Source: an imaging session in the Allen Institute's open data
# One missing image, different answers: VIP interneurons in four visual areas of a watching mouse

When an image drops out of a familiar rhythm, VIP interneurons in mouse visual cortex become active. It is tempting to picture this as one alarm, broadcast to the whole visual cortex. In the mouse described here, four areas were recorded at once and they did not behave as one. Over an hour of unrewarded viewing, the response to a missing image more than doubled in primary visual cortex (V1), but did not grow in three higher areas. On the few occasions when the mouse stood still, the higher areas stopped responding and V1 carried on at half strength. Within V1, cells only 100 µm apart in depth responded about 0.4 s apart in time.

All of this comes from one session in one animal. It suggests that the response is largely a recovery from the suppression left by the last image, with its size set separately in V1 and the higher areas.

## The cells and the experiment

VIP cells, named for the vasoactive intestinal peptide they contain, are inhibitory neurons that mainly inhibit other inhibitory neurons. Their chief targets are somatostatin (SST) cells, which inhibit the dendrites of pyramidal cells and also inhibit VIP cells in return. Active VIP cells are therefore thought to free pyramidal cells from inhibition. Other work has shown that running excites them and that high-contrast stimuli suppress them (Millman and colleagues, eLife, 2020). In trained mice, familiar images suppress them and novel images drive them. When a familiar image is omitted, their activity ramps upward (Garrett and colleagues, eLife, 2020).

The mouse, a 140-day-old female, had been trained to lick for water when a flashing image changed. She had seen the same eight natural images in 13 earlier sessions and had met omissions in three. This was her first passive session, with the spout withdrawn. For an hour, images appeared for 0.25 s every 0.75 s. The image changed 354 times and was left out 196 times. Five minutes of grey screen came before and after, and ten plays of a 30-second film closed the session. She ran for 92% of the hour, at a median of 32 cm/s.

The calcium indicator GCaMP6f reported the activity of 72 VIP cells: 25 in V1, 19 in the lateromedial area (LM), 11 in the anterolateral area (AL) and 17 in the anteromedial area (AM). Each area was sampled in one patch, with an upper plane near 170 µm and a deep plane near 270 µm. Activity is given as a percentage of resting fluorescence. The "omission response" is the extra rise 0.5 to 0.9 s after an image was due, compared with an ordinary flash.

The standard result held. Omissions excited 59 of the 72 cells, and the ramp usually climbed until the next image cut it off. The median response was 25% in V1, 9% in LM and about 3% in AL and AM. Thirty-two cells responded by more than 10% and are called strong cells below: 19 in V1, eight in LM, two in AL and three in AM.

## Over the hour, the response grows only in V1

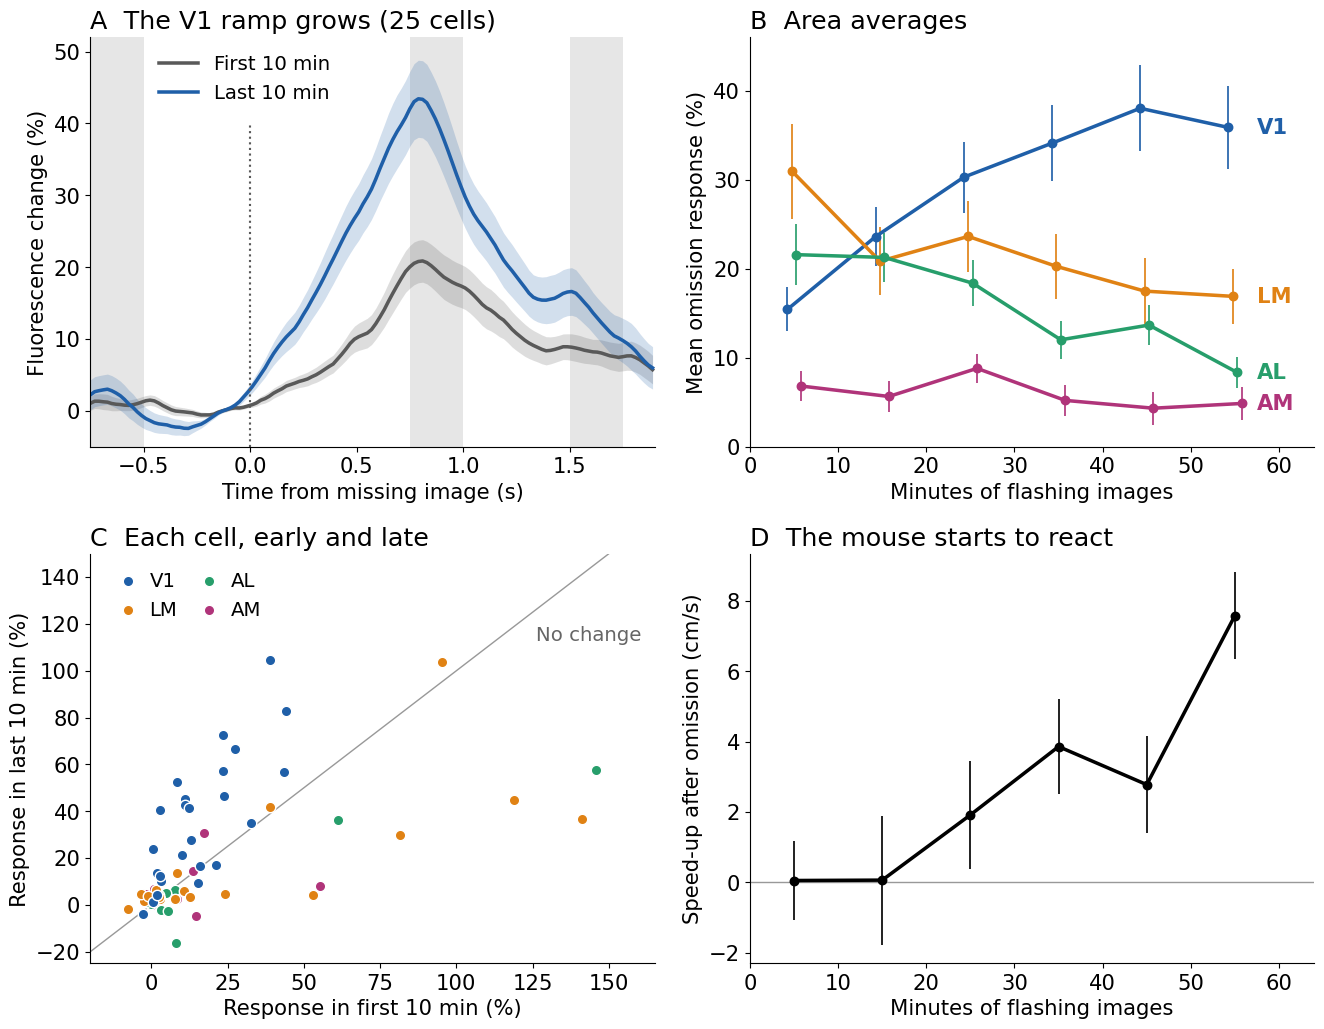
Grey bars in panel A mark the images, and the dotted line marks the missing one. V1 cells responded by an average of 16% in the first ten minutes and 36% in the last ten (panels A and B, with standard errors). The growth was widespread: 22 of the 25 cells ended higher than they began (panel C). Ten grew significantly, nine of them in the upper plane, and none shrank significantly.

The V1 cells did not simply become easier to see. The focus probably drifted, since more than half of all cells dimmed or brightened by over a quarter against their background. But the response at least doubled both in V1 cells that dimmed and in those that brightened. V1's largest bursts on a grey screen were the same size before and after the hour (189% and 187%). Its response also grew when only omissions during running were counted. Arousal is harder to dismiss, because the pupil widened by about 11% over the hour. With pupil size and other behaviour allowed for, about three quarters of V1's growth remained, but it was only marginally significant.

None of the 47 higher-area cells grew significantly, and five shrank. Their average fell from 20% to 11%, but the median cell stayed near 4%, and six very responsive cells accounted for nine tenths of the fall. Four of the six also dimmed by a third or more, and LM's bursts on the grey screen shrank by about a quarter, so some of the fall may be lost signal. Only in AL, where one cell carried most of it, did the decline survive the allowance for pupil and behaviour.

The mouse changed too (panel D). For the first 20 minutes an omission had no average effect on her speed. By the last ten minutes she sped up by 7.6 cm/s after each one, on average. Mice in a related dataset slowed down after omissions (Nitzan and Buzsáki, Science Advances, 2025). Her surge is unlikely to have caused the ramp. Even in the last ten minutes it began about 0.3 to 0.4 s after the missing image, when the ramp was already under way. Over the hour, V1 responded almost as well when she slowed (28%) as when she sped up (31%). Omissions brought no extra eye movements. The pupil narrowed by about 2%, probably because the grey screen, though nominally matched to the images, gave off more light.

One guess is that thousands of repetitions gradually weaken the inhibition that each image leaves on upper V1 cells, so that they escape it further during a gap. Another is that the mouse was learning to treat omissions as meaningful, and that V1 and her running both reflected this. A single hour cannot separate these from a slow change in arousal.

## V1 and the higher areas respond separately

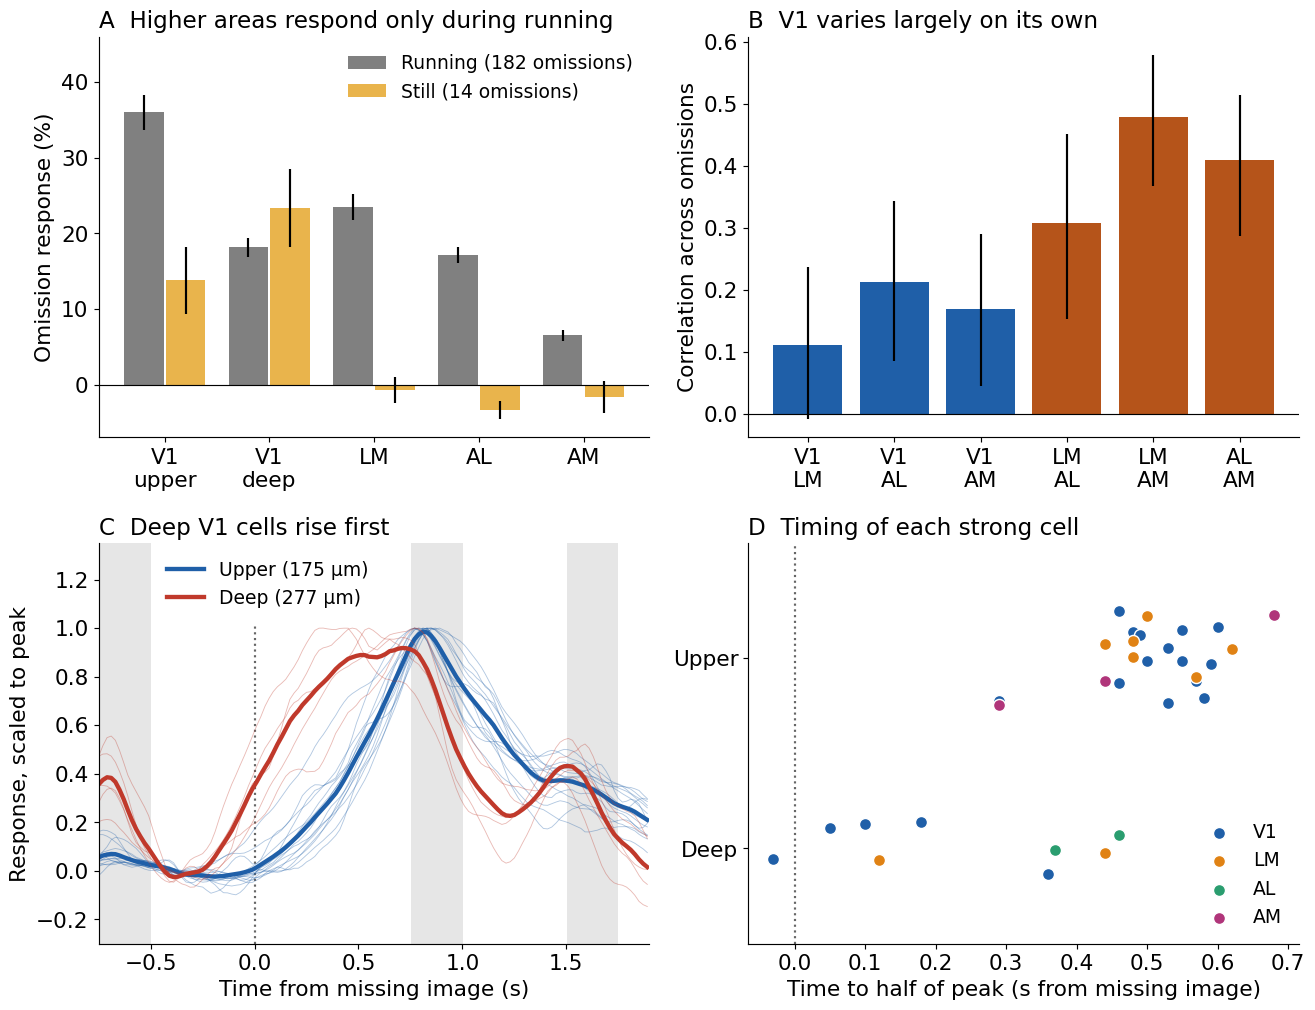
**The higher areas responded only during running.** Fourteen omissions caught the mouse still or nearly so (panel A). On those occasions the higher-area response vanished, falling from 16% to −2%. Upper V1 cells fell from 36% to 14% but still responded. Deep V1 cells as a group lost nothing (18% running, 23% still), thanks to two cells that responded more at rest. Running acted like a switch: once the mouse was moving, her speed had no detectable bearing on the response in any area.

Fourteen omissions are few, and half of them fell within about two minutes. Still, the loss in LM, AL and upper V1 held against running omissions close by in time. In AM, where responses were small anyway, it did not. One possible mechanism is that a gap only removes inhibition, so a VIP cell also needs excitation in order to fire. Running, which is known to excite these cells, may supply nearly all of it in the higher areas. V1 cells seem to have another source.

**V1 had its own large and small responses.** The upper V1 population answered a tenth of omissions with about 5% or less and another tenth with 75% or more. These swings were shared locally: one half of the V1 cells tracked the other half with a correlation of 0.71, after allowing for time, behaviour and image. Yet V1 said little about what the other areas did on the same omission (panel B, with 95% intervals). It correlated with LM at 0.11, with AL at 0.21 and with AM at 0.17. The three higher areas correlated with one another at 0.31 to 0.48, even though LM and AM lie on opposite sides of V1.

Sideways distance mattered little within upper V1. Pairs of strong cells less than 100 µm apart correlated at 0.31 and pairs more than 200 µm apart at 0.26, a difference within chance. Deep V1 cells each went their own way, correlating at only 0.05 with upper cells and 0.04 with one another.

If one broadcast signal set the size of each response, all four areas should have risen and fallen together. The pattern fits better with one input shared across the upper V1 patch and another shared by the higher areas. It was not special to omissions, since brief fluctuations on a steady grey screen grouped the areas in the same way. The separation has limits, however. Overall activity in V1 and LM on that screen correlated at 0.44. A study of several mice found that omissions increased coactivation of upper VIP cells in V1 and LM (Najafi and colleagues, iScience, 2025). The V1 patch here may also have viewed a different part of the screen from the other patches.

## In V1, deep cells rise first

The ramp had an early and a late form (panels C and D above). The five strong cells in deep V1 reached half their peak a median of 0.10 s after the image was due. The 14 strong cells in upper V1 took 0.53 s. Outside V1 there was no clear depth rule: one strong deep cell was early, but the other three took about 0.4 s, close to the upper cells. Timing was a stable trait of each cell, agreeing between alternate omissions at a correlation of 0.93.

The two forms carry different information. The strong deep V1 cells rose by a median of 12% in an ordinary half-second gap, so they followed the rhythm of the flashes. Three of them peaked about half a second into an omission and stopped climbing before the next image came. Upper V1 cells rose by only 1% in an ordinary gap and became strongly active when the gap ran long. They were therefore much more selective for omissions.

The difference does not seem to come from imaging at two depths. Two clusters of what look like axon terminals in the deep V1 plane fluctuated with the upper cells, and they kept the late timing (0.43 and 0.51 s). Najafi and colleagues found no significant difference in VIP response size across depths, so timing may be the more telling property. A plausible guess is that deep and upper cells are different VIP subtypes, or that upper cells receive longer-lasting inhibition. Either could make them recover from an image at different speeds.

## The ramp looks like release from suppression

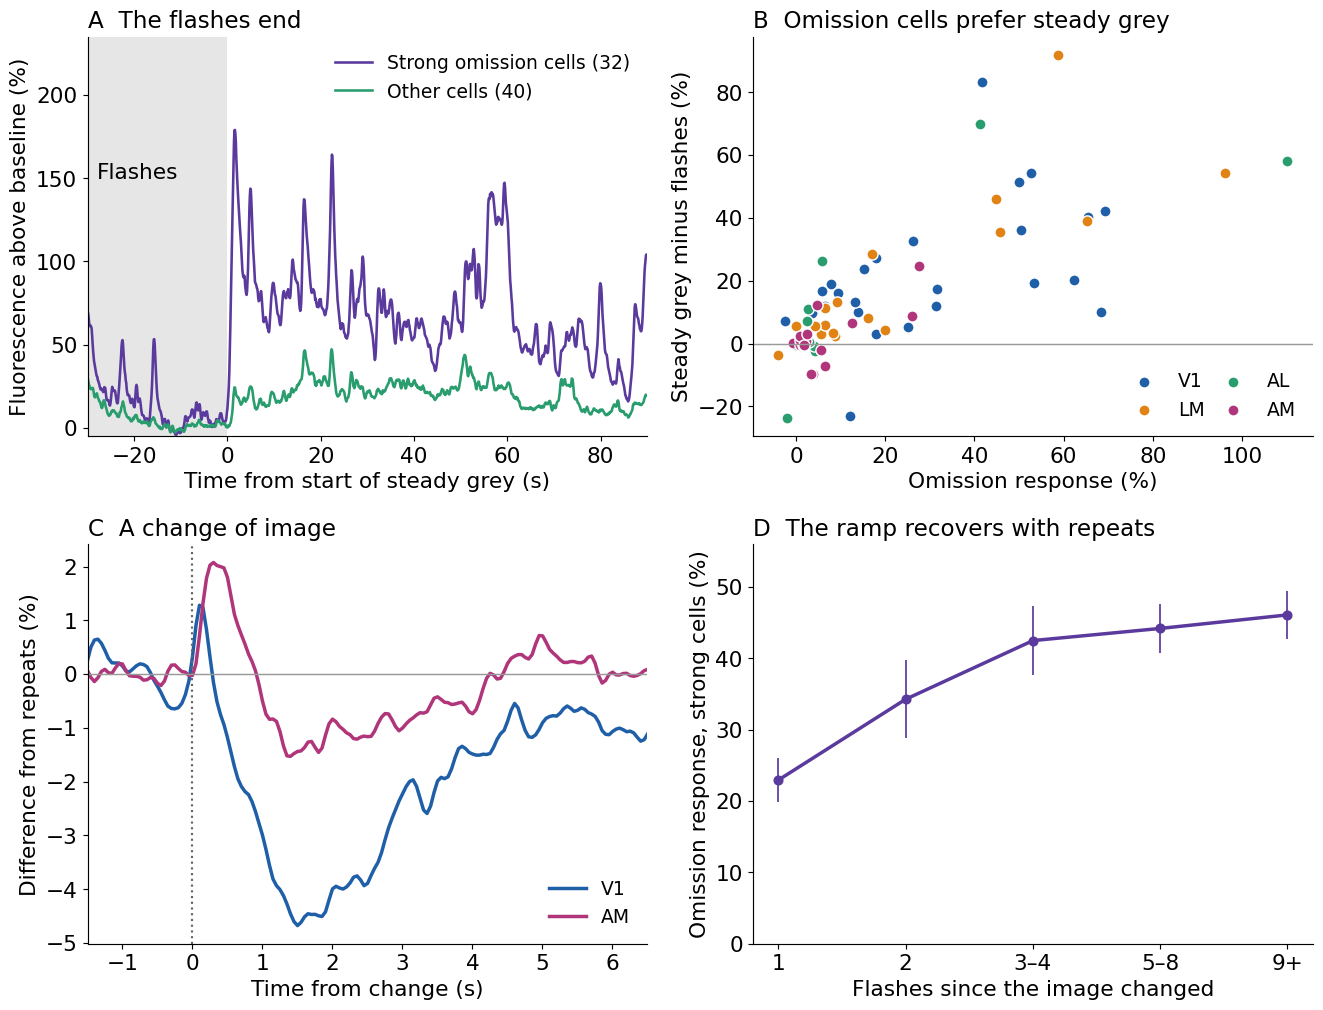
**Omission cells are cells that prefer a blank screen.** When the flashes ended for good, the strong cells kept climbing past the point where an image would normally have stopped them (panel A). They peaked 1.6 s after the first missing image at about 190%, three times their average omission peak. They were still at 45% in the fifth minute of grey, long after any image could have been expected.

Over both grey periods, leaving out the first minute of each, strong cells averaged 45%, against 15% during the flashes. The other cells barely differed (11% against 7%). A cell's preference for steady grey predicted its omission response with a rank correlation of 0.78 (panel B). The relation held within V1, LM and AL separately, though not within AM. It also held for the grey period before any image had been shown (0.62).

The simplest reading is that the stream of images holds these cells down, and an omission is the first second of their escape. This agrees with electrical recordings in which visual cortical firing ramps through an omission with no break at the expected time (Nitzan and Buzsáki). It does not exclude a part for expectation. Upper V1 cells began to rise at about the moment the image was due, and the overshoot at the end of the flashes could be either rebound or surprise. Only a varied rhythm could tell these apart.

**A changed image deepens the suppression.** A change also breaks the pattern, but it pushed the strong cells down. Thirty of the 32 fell, and the group dropped by about 6 percentage points. The dip was deepest about 1.5 s after the change and had largely gone by 5 s (panel C shows the whole V1 and AM populations). The more a cell responded to omissions, the more a change suppressed it (rank correlation 0.71).

The suppression reached into the omission response itself (panel D). When the gap came directly after the first flash of a changed image, strong cells responded by 23%. After two flashes they gave 34%, and after three or more, 45%. Reward cannot explain the effect, because there was none, and the dip remained when the mouse held her speed.

The probable mechanism is adaptation in the cells that inhibit them. A fresh image would drive pyramidal and SST cells hard, and a repeated one less so. In other experiments, most SST cells in V1 weakened over seconds of stimulation while VIP cells strengthened (Heintz and colleagues, Nature Communications, 2022). SST cells were not recorded here, so their role is an inference.

## Other VIP cells answer to beginnings

Many cells that did little during omissions responded when something started. Twelve cells were briefly excited by an image change, by a median of 4%, peaking at about 0.35 s. Seven of the 17 AM cells did this, along with four in LM and one in AL. V1 gave only a smaller, earlier blip. Only two of the twelve were strong omission cells. Their response was the same whether or not the mouse slowed at the change. When the familiar flashes first began, the 40 cells with little omission response rose from 11% to 39%, while the strong cells fell from 52% to 34%.

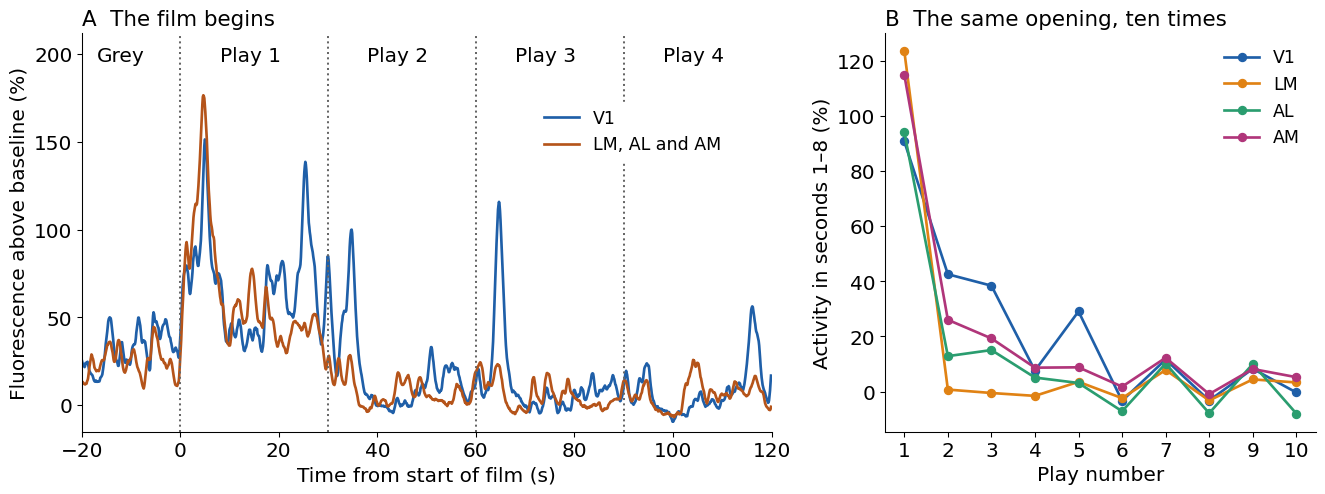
The start of the film had a far larger effect, and it reached both groups. Those 40 cells rose from 9% to 116%, and the strong cells from 51% to 92%. During seconds 1 to 8 of the first play, higher-area cells averaged 114%. During the same scene 30 seconds later they averaged 13%, and over all nine repeats, 5%. LM fell from 124% to 1% in a single repeat. V1 let go more slowly, giving 91%, 43% and 38% on the first three plays. For 54 of the 72 cells, the first play was the strongest of the ten.

Leaving aside the first minute of recording, 20 cells reached their highest activity of the whole session in the film's first ten seconds. Ten of them were in AM, and 16 were not strong omission cells. AM's weak omission response therefore does not mean that its cells were unhealthy or unresponsive.

Running speed was similar on the first two plays (27 and 31 cm/s), and average pupil size was almost identical. But the film began only once, the pupil did jump at that moment, and only the first play followed a grey screen. The film routinely closes these imaging sessions, so she had probably seen it on earlier days. A burst of arousal, or input recovered from adaptation after five blank minutes, could explain the response without any true novelty.

## What the circuit seems to do

In this mouse, VIP cells leaned towards one of two overlapping jobs. Some, common in V1, were held down by familiar images and recovered when the images stopped, in V1 early in the deep plane and late in the upper one. Others, common in AM, did little in a gap and responded when the visual scene became different. If VIP activity frees pyramidal dendrites from inhibition, as other work suggests, the first group would make cortex more sensitive when input is missing, and the second when input changes. That consequence was not measured here.

What the session does show is that the size of the omission response was no fixed property of an area. It depended on how recently the image had changed, on whether the mouse was running, and on how long she had been watching. The same V1 cells answered a missing image more than twice as strongly at the end of the hour as at its start.

